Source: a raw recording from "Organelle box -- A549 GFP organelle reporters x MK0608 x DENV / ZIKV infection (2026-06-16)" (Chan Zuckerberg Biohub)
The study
Live A549 human lung adenocarcinoma cells carry one GFP organelle marker and one mCherry virus reporter. Wells are uninfected or infected with dengue (DENV) or Zika virus, with MK-0608, an inhibitor of viral genome replication, or its solvent DMSO.

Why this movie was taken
It is one of 16 fields of the dengue plus DMSO condition for this marker, part of a systematic collection and not chosen for what it shows. Top left: GFP-G3BP1, a stress granule marker. Top right: label-free phase, one plane. Bottom left: mCherry pAL40, a DENV infection sensor; from general knowledge, not the record, such sensors are anchored in the endoplasmic reticulum and move into the nucleus when cut by the viral protease. Bottom right: merge, GFP green, mCherry magenta. Four frames, at 0, 6, 12 and 18 h after the first; filming began a few hours after virus was added, dose not given. Spinning-disk confocal, 0.353 µm per pixel. GFP is a maximum projection that may miss part of the cell depth. Display uses gamma 0.7 and fixed contrast; bright parts can saturate. Bleaching, drift and focus are uncorrected. Cells can move, divide or detach unseen between frames.

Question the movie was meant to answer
In dengue-exposed cells without drug, do the distributions of G3BP1 and the infection sensor change over 18 h, and if so, in which cells and when?

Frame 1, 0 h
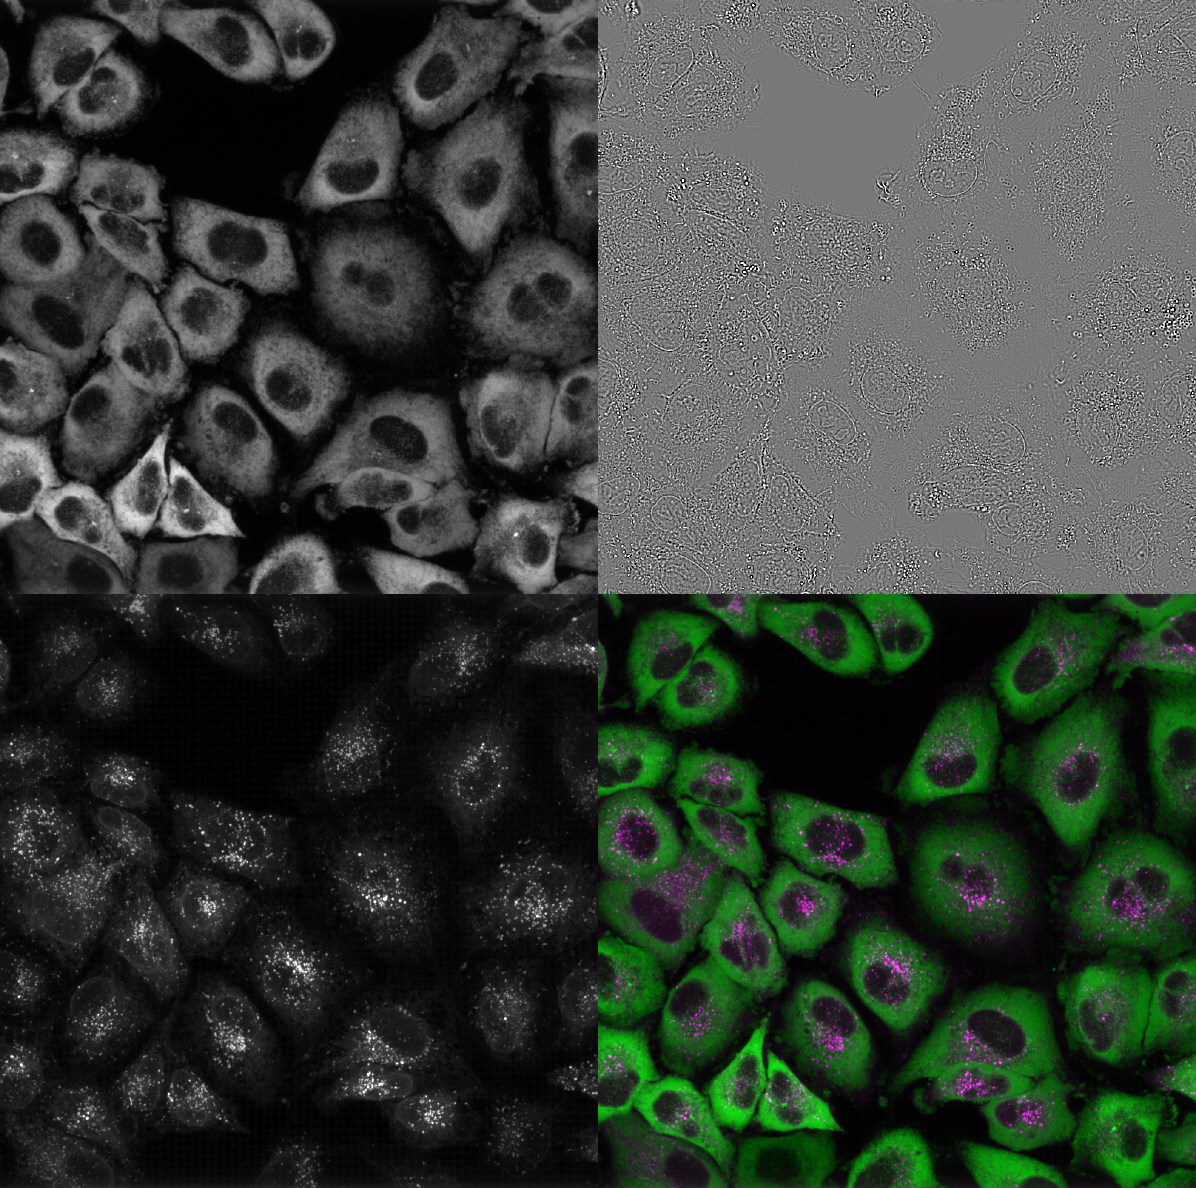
These A549 lung carcinoma cells carry two reporters of a possible dengue infection. G3BP1 is an RNA-binding protein that normally stays dispersed in the cytosol. When stress kinases such as PKR, which senses double-stranded RNA, stall translation, released mRNA lets G3BP1 condense into stress granules; in other studies, flaviviruses often suppress this (PMC5225315). The pAL40 sensor should sit on the ER, where dengue translates and replicates its genome, until the viral NS2B-NS3 protease frees its mCherry to enter the nucleus. With only DMSO present, replication is unhindered, so the film asks which cells cross either threshold.

At this point neither response is evident. G3BP1 fills the cytoplasm evenly and is largely kept out of the nuclei, its level varying between cells, probably through unequal expression. A few cells hold one or two small bright foci beside the nucleus, too few to make a convincing stress granule response; uninfected cells of the same experiment hold similar ones. The sensor has not accumulated in any nucleus: nuclei are no brighter than the faint reticular haze around them, and nuclear rims in some cells fit ER. Its strongest signal is perinuclear puncta, probably lysosomes, where acid-resistant mCherry builds up after turnover. Early infection is not excluded, since entry and first translation precede detectable cleavage.

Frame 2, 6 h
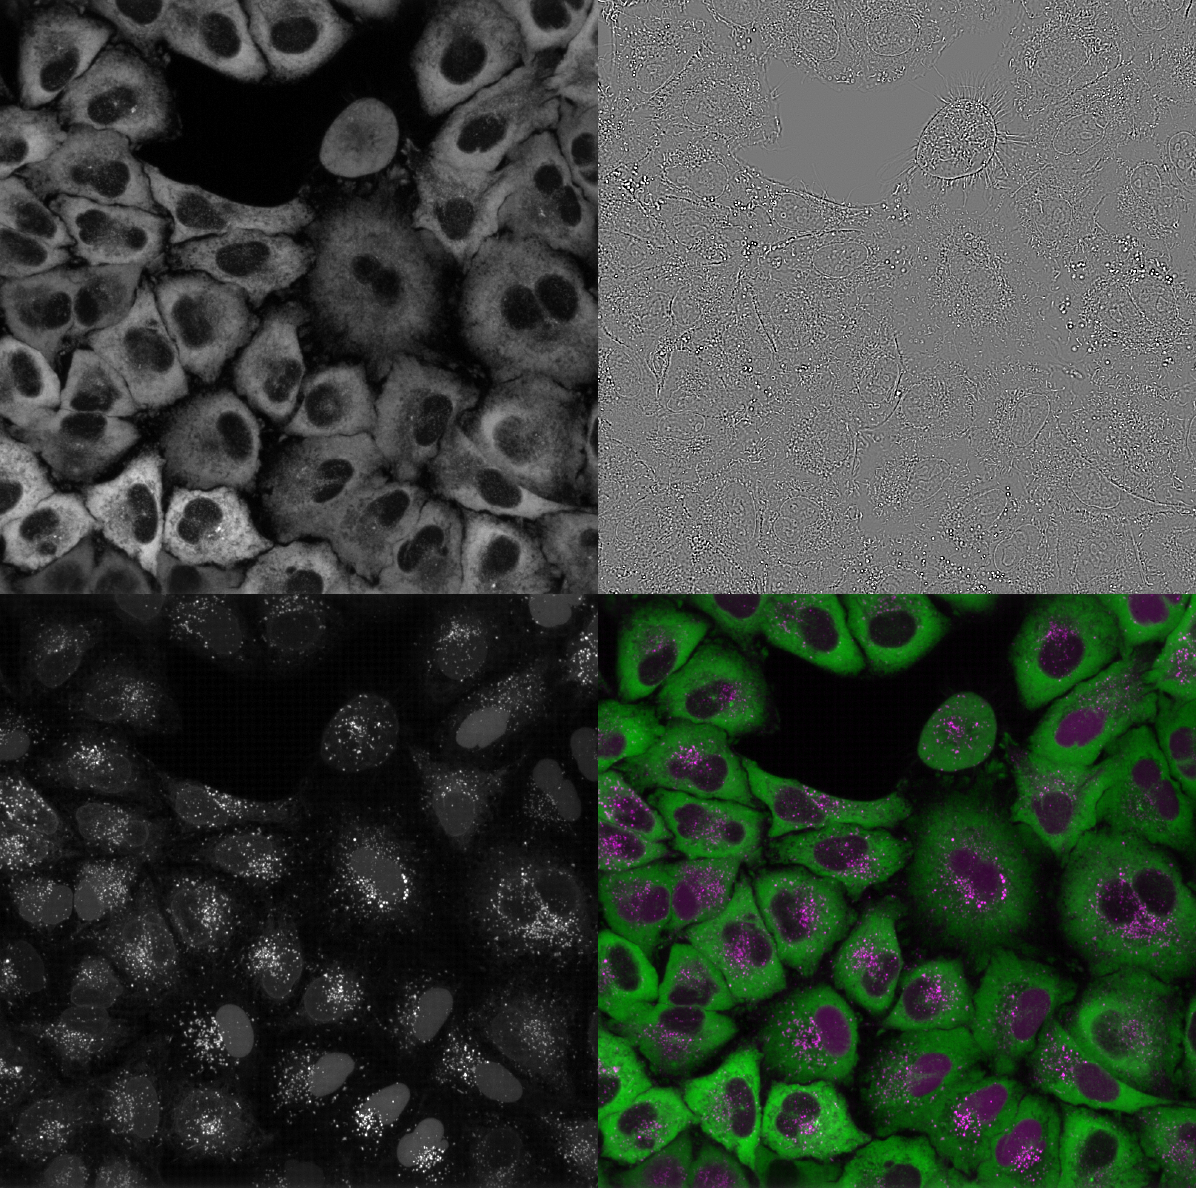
Dengue protease now appears active in a subset of cells. About a dozen nuclei have filled evenly and clearly with mCherry, most strongly in a group in the lower part of the field and one cell at the upper right, and less strongly in a large, spread binucleate cell in the middle of the field; several more are faintly filled. This fits NS2B-NS3 freeing the sensor from the ER membrane for nuclear import, and uninfected wells of the experiment show essentially no such filling at this time. Many neighbours keep nuclei no brighter than their ER, including a second large binucleate cell at the right edge, so they are probably uninfected or lagging. The grading may reflect timing, viral load or sensor expression, and one interval cannot separate these.

G3BP1 stays dispersed in the cytosol of the sensor-positive cells, so cleavage here is not accompanied by visible stress granules. PKR may not yet be triggered, or the virus may be suppressing assembly. The few foci in strongly expressing cells beside dim nuclei resemble those at 0 h, which argues against an infection response.

One cell at the gap has rounded up on retraction fibres, with G3BP1 throughout and no excluded nucleus, probably mitosis with its nuclear envelope broken down.

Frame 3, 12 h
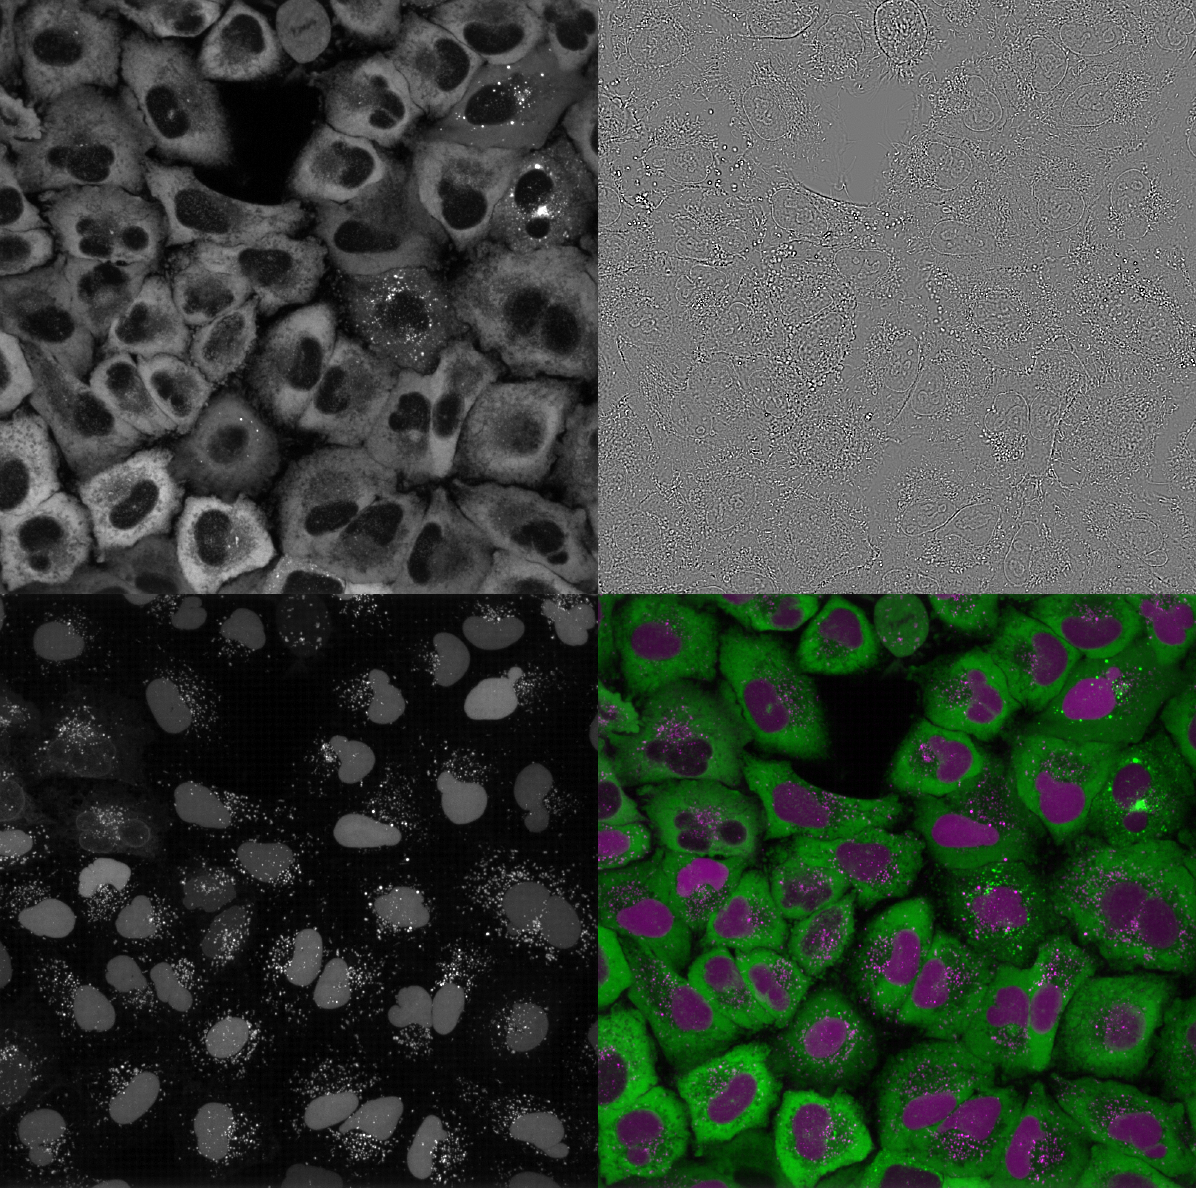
Dengue protease activity has spread from a subset to most cells. Most nuclei now hold mCherry, and those cells have lost the ER haze, as expected if the membrane-bound sensor is being consumed. Two multinucleate cells on the left, and another cell at the left edge, still have dim nuclei with sensor at their rims, so they are uninfected or below threshold. So many conversions in one interval suggest staggered first-round infections rather than spread between cells; many dark neighbours at 6 h were probably just lagging.

A second response has begun in a minority. Three sensor-positive cells have gathered G3BP1 into many foci or large perinuclear clumps, a fourth, cut by the lower edge, holds many fine foci, and a fifth has a few. The cytosol between foci is not consistently dimmer, so only part of the G3BP1 has condensed. By position, the three strongest responders probably correspond to cells already positive at 6 h, placing assembly after cleavage. Accumulating double-stranded RNA may have activated PKR to form stress granules. In other work A549 cells given double-stranded RNA make small RNase L-dependent G3BP1 bodies instead (PMC7008361), and G3BP1 alone cannot separate the two. Most positive cells keep G3BP1 dispersed, so cleavage alone is insufficient.

A rounded cell with a bar-like chromosome plate is in mitosis.

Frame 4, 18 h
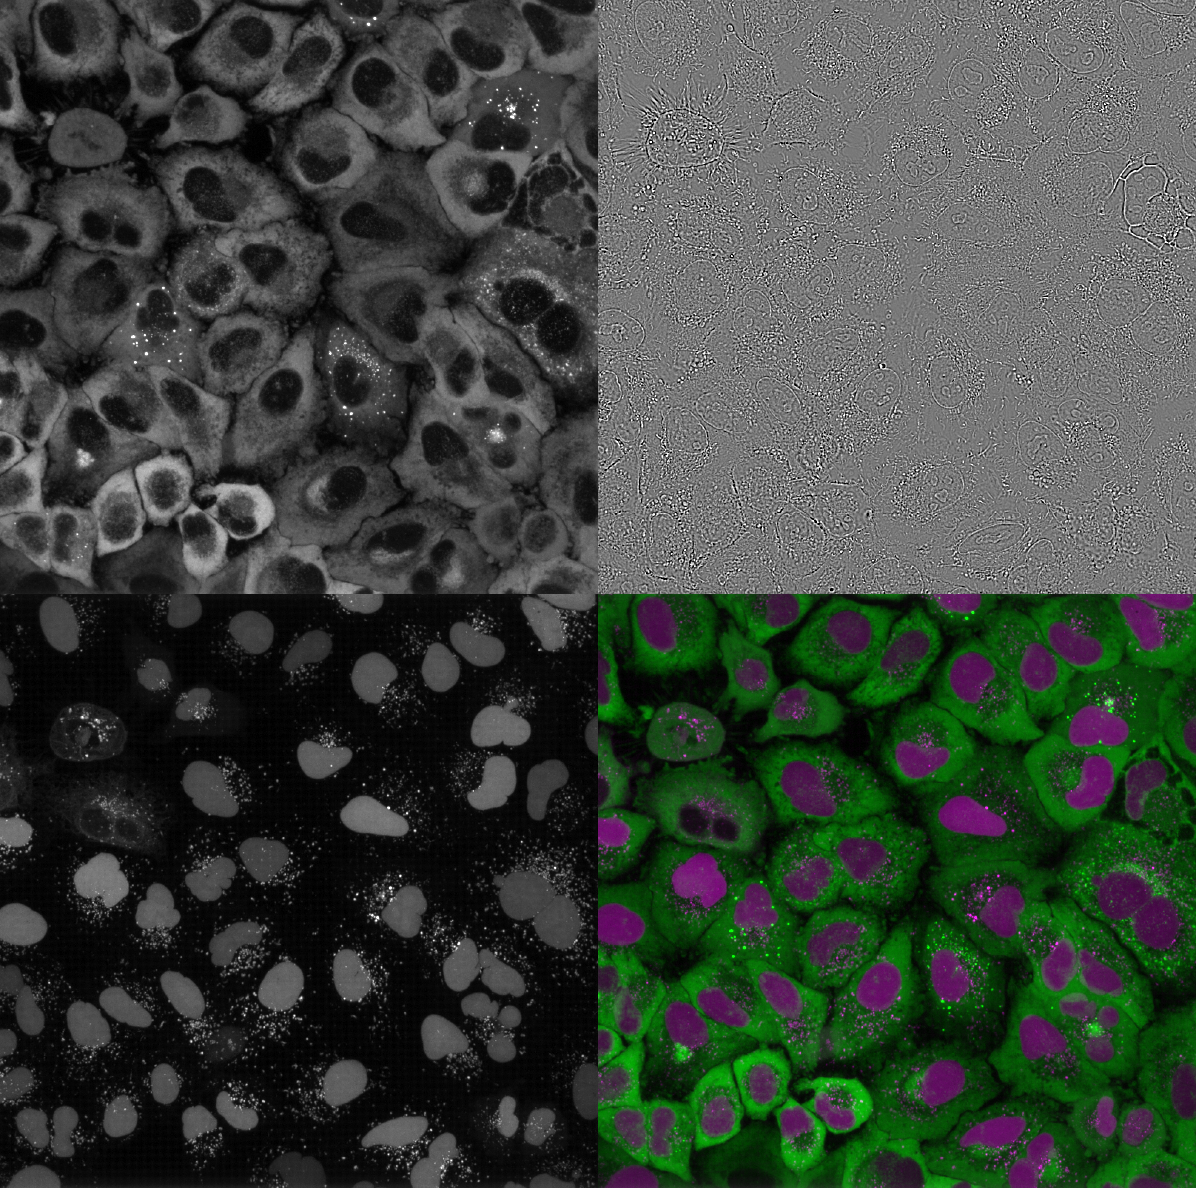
Sensor cleavage is now almost complete, while the G3BP1 response appears in scattered cells and does not synchronise. Nearly every nucleus holds mCherry. The clear holdout is a multinucleate cell on the left with sensor at its nuclear rims, and a cell cut by the left edge also keeps ER haze. The other multinucleate holdout has probably become the rounded cell beside it; this has a chromosome plate, so it is in mitosis and nuclear import cannot be scored.

About six cells hold scattered G3BP1 foci. One, at the upper right, has kept them since 12 h; most others are new, including the large binucleate cell at the right edge, whose nuclei were unfilled at 6 h and sensor-filled with dispersed G3BP1 at 12 h. That delay again places assembly after cleavage. In the middle of the field, a cell matching a 12 h responder in position, nuclear size and sensor level now has dispersed G3BP1, so its foci probably dissolved, unless two neighbours changed places. Other cells carry one juxtanuclear clump or a diffuse crescent, perhaps G3BP1 near viral RNA or simply thicker cytoplasm.

The cell with the largest clumps at 12 h has lost them and has retracted inside balloon-like, G3BP1-poor swellings, its nucleus still whole and sensor-filled. It is probably dying, so its clumps may have reflected terminal damage. Most positive cells still keep G3BP1 dispersed, and spreading cells have nearly closed the gap, so most of the layer looks intact.

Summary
Dengue translates its polyprotein at the ER. There, its protease should cut the sensor, which sends mCherry into the nucleus, while sensing of viral RNA may later stall translation and condense G3BP1. At 0 h neither response was evident: no nucleus had accumulated sensor and G3BP1 filled the cytosol. By 6 h about a dozen nuclei had clearly taken up mCherry, with more filling faintly, while G3BP1 stayed dispersed. By 12 h most nuclei were positive, the ER haze had faded, and a few positive cells held many G3BP1 foci. By 18 h nearly every nucleus was positive and about six cells held scattered foci, with others showing single clumps. At least one cell kept its foci from 12 to 18 h, while another probably dissolved them. Cells continued to round up for mitosis and nearly closed the gap, although one cell ballooned and probably died.

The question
Both distributions change, so the movie answers the question partly. The sensor answer is clear: it moves into a subset of nuclei between 0 and 6 h, most by 12 h, and nearly all by 18 h. G3BP1 changes only in a minority of sensor-positive cells, first at 12 h and in more at 18 h. The binucleate cell at the right edge shows the order best: nuclei unfilled at 6 h, filled with G3BP1 dispersed at 12 h, foci at 18 h. Six-hour gaps blur onset times and many cell identities, and short-lived granules could be missed. Companion fields strengthen dengue as the cause. In two uninfected fields almost no nuclei fill over 18 h and no cell gathers scattered G3BP1 foci. In two dengue fields with MK-0608, filling is delayed, with few or no nuclei at 6 h, about a fifth to a third at 12 h and two-thirds at 18 h, and foci are seen in a few cells only at 18 h. So the sensor result is secure, and the G3BP1 link is likely but rests on few cells, with no second granule marker.

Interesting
First, a multinucleate cell on the left still excludes the sensor at 18 h among positive neighbours, and two such cells did so at 12 h. They may have escaped infection or blocked it early, but other multinucleate cells convert, so ploidy alone does not protect. The observation is firm, the cause unknown; viral RNA FISH or NS3 staining would separate these.

Second, G3BP1 forms scattered foci in some cells but one compact juxtanuclear clump in others at 18 h. The foci could be PKR-dependent stress granules or the RNase L-dependent bodies that A549 cells make in response to double-stranded RNA (PMC7008361), which are also reported in flavivirus infection (PMC11234502); the clumps could be aggregates or fused granules. I am moderately sure the forms differ; staining for TIA1, poly(A) RNA and dsRNA, plus cycloheximide and PKR or RNase L knockout, would test this.

Third, sensor puncta shrink by about a fifth in mean area from 0 to 18 h, while those in two uninfected fields keep their size. The brightest also dim, which uninfected cells share to a lesser degree, so bleaching or focus may add to that part. If the puncta are lysosomal, they may be receiving less ER-bound sensor once it is cut. Confidence is low to moderate; LAMP1 imaging with an uncleavable sensor would help.

